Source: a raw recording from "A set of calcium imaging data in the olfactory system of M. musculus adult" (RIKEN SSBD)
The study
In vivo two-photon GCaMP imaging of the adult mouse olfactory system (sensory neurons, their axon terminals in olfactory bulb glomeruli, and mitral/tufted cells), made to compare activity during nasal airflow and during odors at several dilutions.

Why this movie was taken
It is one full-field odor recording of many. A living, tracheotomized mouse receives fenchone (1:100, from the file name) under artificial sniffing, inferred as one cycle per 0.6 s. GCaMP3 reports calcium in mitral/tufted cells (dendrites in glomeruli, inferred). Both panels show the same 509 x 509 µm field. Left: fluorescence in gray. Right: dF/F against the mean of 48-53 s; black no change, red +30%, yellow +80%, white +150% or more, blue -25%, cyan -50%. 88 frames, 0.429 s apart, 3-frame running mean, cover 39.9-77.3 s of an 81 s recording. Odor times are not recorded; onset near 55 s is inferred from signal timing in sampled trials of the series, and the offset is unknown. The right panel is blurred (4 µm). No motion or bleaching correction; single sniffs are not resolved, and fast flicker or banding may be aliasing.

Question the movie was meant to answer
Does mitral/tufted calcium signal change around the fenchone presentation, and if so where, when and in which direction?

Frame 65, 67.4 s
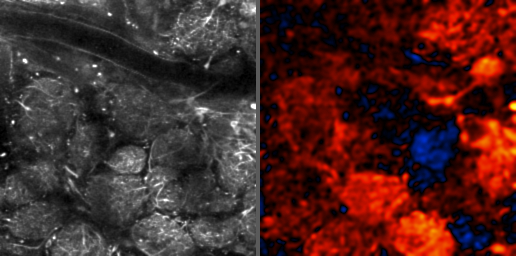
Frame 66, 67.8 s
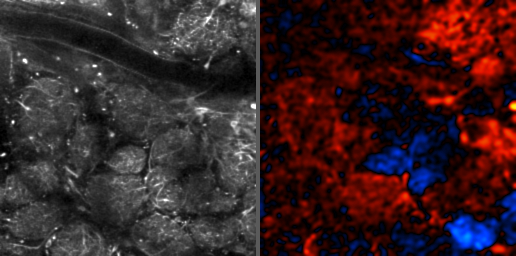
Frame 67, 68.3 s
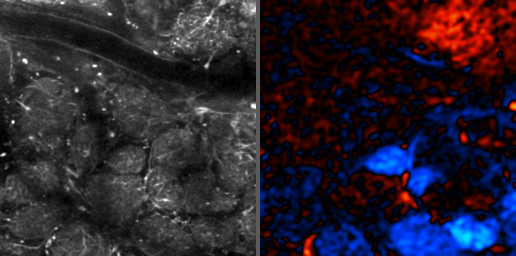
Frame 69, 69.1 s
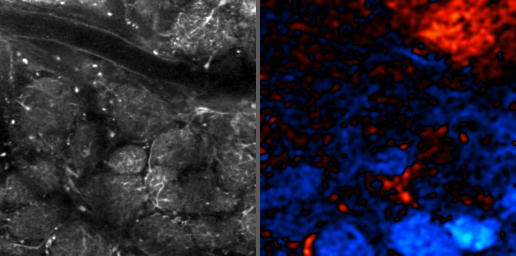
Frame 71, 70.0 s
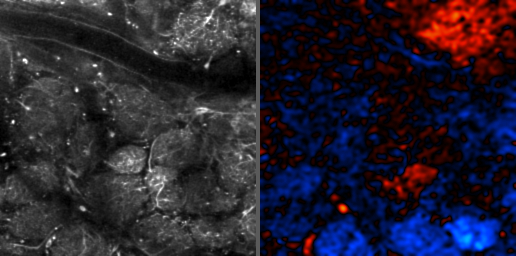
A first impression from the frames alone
Depth of post-odor depression follows pre-odor sniff-beat coupling, not the strength of odor excitation. Seen: the large glomerulus, excited above 110%, only returns near baseline, whereas the weakly or briefly excited compact and mesh-like ones fall about 30-40% below it. My notes found that depth follows the pre-odor waver in three trials. Simple exhaustion or calcium-dependent fatigue predicts the opposite ranking. Inference: airflow-driven input is transiently lost, or inhibition is visible only where there is resting calcium to lose. The formerly suppressed glomerulus also wavered with airflow yet did not undershoot, so the rule has an informative exception. A pause in nasal flow during valve switching could produce much of this pattern and must be excluded.

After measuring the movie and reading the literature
Some glomeruli dip below rest after an odor
When the smell ends, 5 of 15 excited units of one mouse olfactory bulb field drop by more than 20% below their resting signal in all three trials, and how far they drop does not follow how strongly the smell excited them; a link to their pulsing with each artificial sniff is seen but is not secure.

The tests this claim most needs, a blank valve switch, a nasal-flow trace and other odors, could not be run. Of those that could, two went against it. The displayed dF/F retains detector offset, which compresses dim regions in both quantities being compared. Subtracting the vessel level drops the correlation between pre-odor waver and trough depth from 0.87 to 0.21-0.31 in 15 excited glomeruli, leaving partial correlations of 0.43-0.52 given brightness. That correction is itself noisy in dim regions. And if the trough were lost sniff drive, the sniff beat should fall in the deep glomeruli; it does in only 2 of 5.

What is secure is the undershoot. After about 12 s of response, excited glomeruli decline together at 67.0-68.3 s. Five of 15 fall more than 20% below rest in 3 of 3 trials, eight more than 9%. Mesh falls by 40-42%, compact 30-36%, while the large glomerulus, excited by about 130%, falls 2-3%. Trial rankings agree at 0.93-0.94, and motion is below a third of a pixel. It is present in the gray panel too. These are repeat trials of one field.

Depth does not follow excitation: rho -0.09 averaged, -0.21 offset-corrected. The first reader's contrast needs correction, since the early glomerulus is strongly excited and still falls 30%. Smaller tiles do show some dependence on peak response.

The waver itself is very probably breath-driven: its power peaks where a 0.6 s sniff should alias. The five deep glomeruli are among the six strongest wavers before offset correction. But waver and brightness covary (0.79), slow fluctuations also predict depth (0.70), and the fixed-frame partial correlation is 0.30, -0.07 and 0.63 in the three trials. With the two non-excited glomeruli included it is not significant. The rule is suggestive in the displayed units, not established.

A full airflow stop is unlikely, because the formerly suppressed glomerulus keeps its beat and rises while others are at trough; a brief dip remains possible. The simplest account is ordinary post-odor suppression, seen where there is resting signal to lose; its sensory or bulbar origin is untested.

Suppression of odor-excited glomeruli after offset, and rebound of suppressed ones, is already reported in awake mice (PMC13066794). Only the sniff-coupling relation would be new, and it needs offset-corrected raw data, several odors and recorded flow. The probable source paper could not be read.

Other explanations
1. Sniff coupling specifically sets depth (first reader's rule). For: uncorrected 0.87 averaged, 0.71 given brightness; five deep glomeruli among the top six wavers. Against: 0.21-0.31 after offset subtraction, partial 0.43-0.52; slow fluctuations predict too; fixed-frame partial absent in one trial of three; not significant when the two non-excited regions are included (0.24-0.34). About 0.2.
2. Loss of airflow-driven input in those glomeruli. For: mesh beat falls to 0.55 and early to 0.80 of pre-odor. Against: compact 1.10, wedge 1.48, corner 1.02, so 2 of 5; rho 0.21. An 8-frame window after a 3-frame mean is a weak test. Included in rival 1; not supported as it stands.
3. Nasal-flow pause at valve closure. For: all decline together at 67.0-68.3 s; no flow trace or blank. Against: the suppressed glomerulus keeps its beat (ratio 1.05) and rises in the trough; half-recoveries range from 0.9 s to over 5 s. Full stop unlikely, brief dip not excluded. About 0.12.
4. Fatigue scaled to excitation: not supported (rho near 0), though 8 px tiles do show peak against depth 0.49-0.56. About 0.08.
5. The undershoot itself is an imaging artefact: about 0.02. The correlation, unlike the undershoot, could be partly a processing product (see tried_and_rejected).

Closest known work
NEAREST: PMC13066794 (passages opened; iScience 2026). Mitral/tufted glomeruli, GCaMP6f, awake mice: odor-excited glomeruli are suppressed after offset and suppressed ones rebound. Same: the basic pattern here. Differs: awake, free breathing; the passages read do not relate depth to pre-odor sniff coupling. What is left as new is only that relation, and it is not secure.
PMC13116878 (passages opened): stable glomerulus-specific resting calcium, lowered by nostril plugging, permitting graded decreases. Differs: no odor-offset test in passages read.
PMC8059884 (passages opened): suppressive mitral/tufted responses nearly always accompany reduced glutamate signal. Differs: during odor mainly.
PMC7378796 (passages opened): sniff-locking of sensory and output neurons; no post-odor depth in passages read.
PMC3610170 (passages opened): warns that offset responses can reflect sniffing.
PMC4585128 (passages opened): habituation from reduced peripheral input; no undershoot in passages read.
PMC5719977, PMC7335155: abstracts only.

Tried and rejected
Could processing produce it? The undershoot: no; it is present in the gray panel as well (compact 77 to 35, mesh 56 to 11 units above vessel) and in three trials. The correlation: partly yes. Retained detector offset shrinks dF/F in dim regions for both waver and depth, and removing it cuts rho to 0.21-0.31. The 3-frame mean attenuates and smears sniffs; 2.3 Hz aliases them.
A minimum also favors wavering traces: a sham pre-odor minimum correlates with waver at 0.81 but spans only -1 to -5%. Fixed frames give 0.81-0.83 in excited glomeruli, partial 0.61; 17 regions 0.67-0.68, partial 0.32-0.34. From frames 70-73 on, the waver relation is weak or gone (0.31 or less).
Sniff-band neighbours at 0.55 and 0.80 Hz also correlate, probably leakage; 0.15 Hz does too (0.70), which is not leakage.
8 px tiles: waver partial 0.26-0.34, not independent.
First color decode was wrong between +30 and +80%; numbers use a check onward.
My first draft called the trough a loss of sniff drive on the basis of mesh and early alone; all 15 glomeruli do not support it.
Missing and not runnable: blank valve switch, nasal flow trace, other odors and dilutions, sensory-axon imaging.

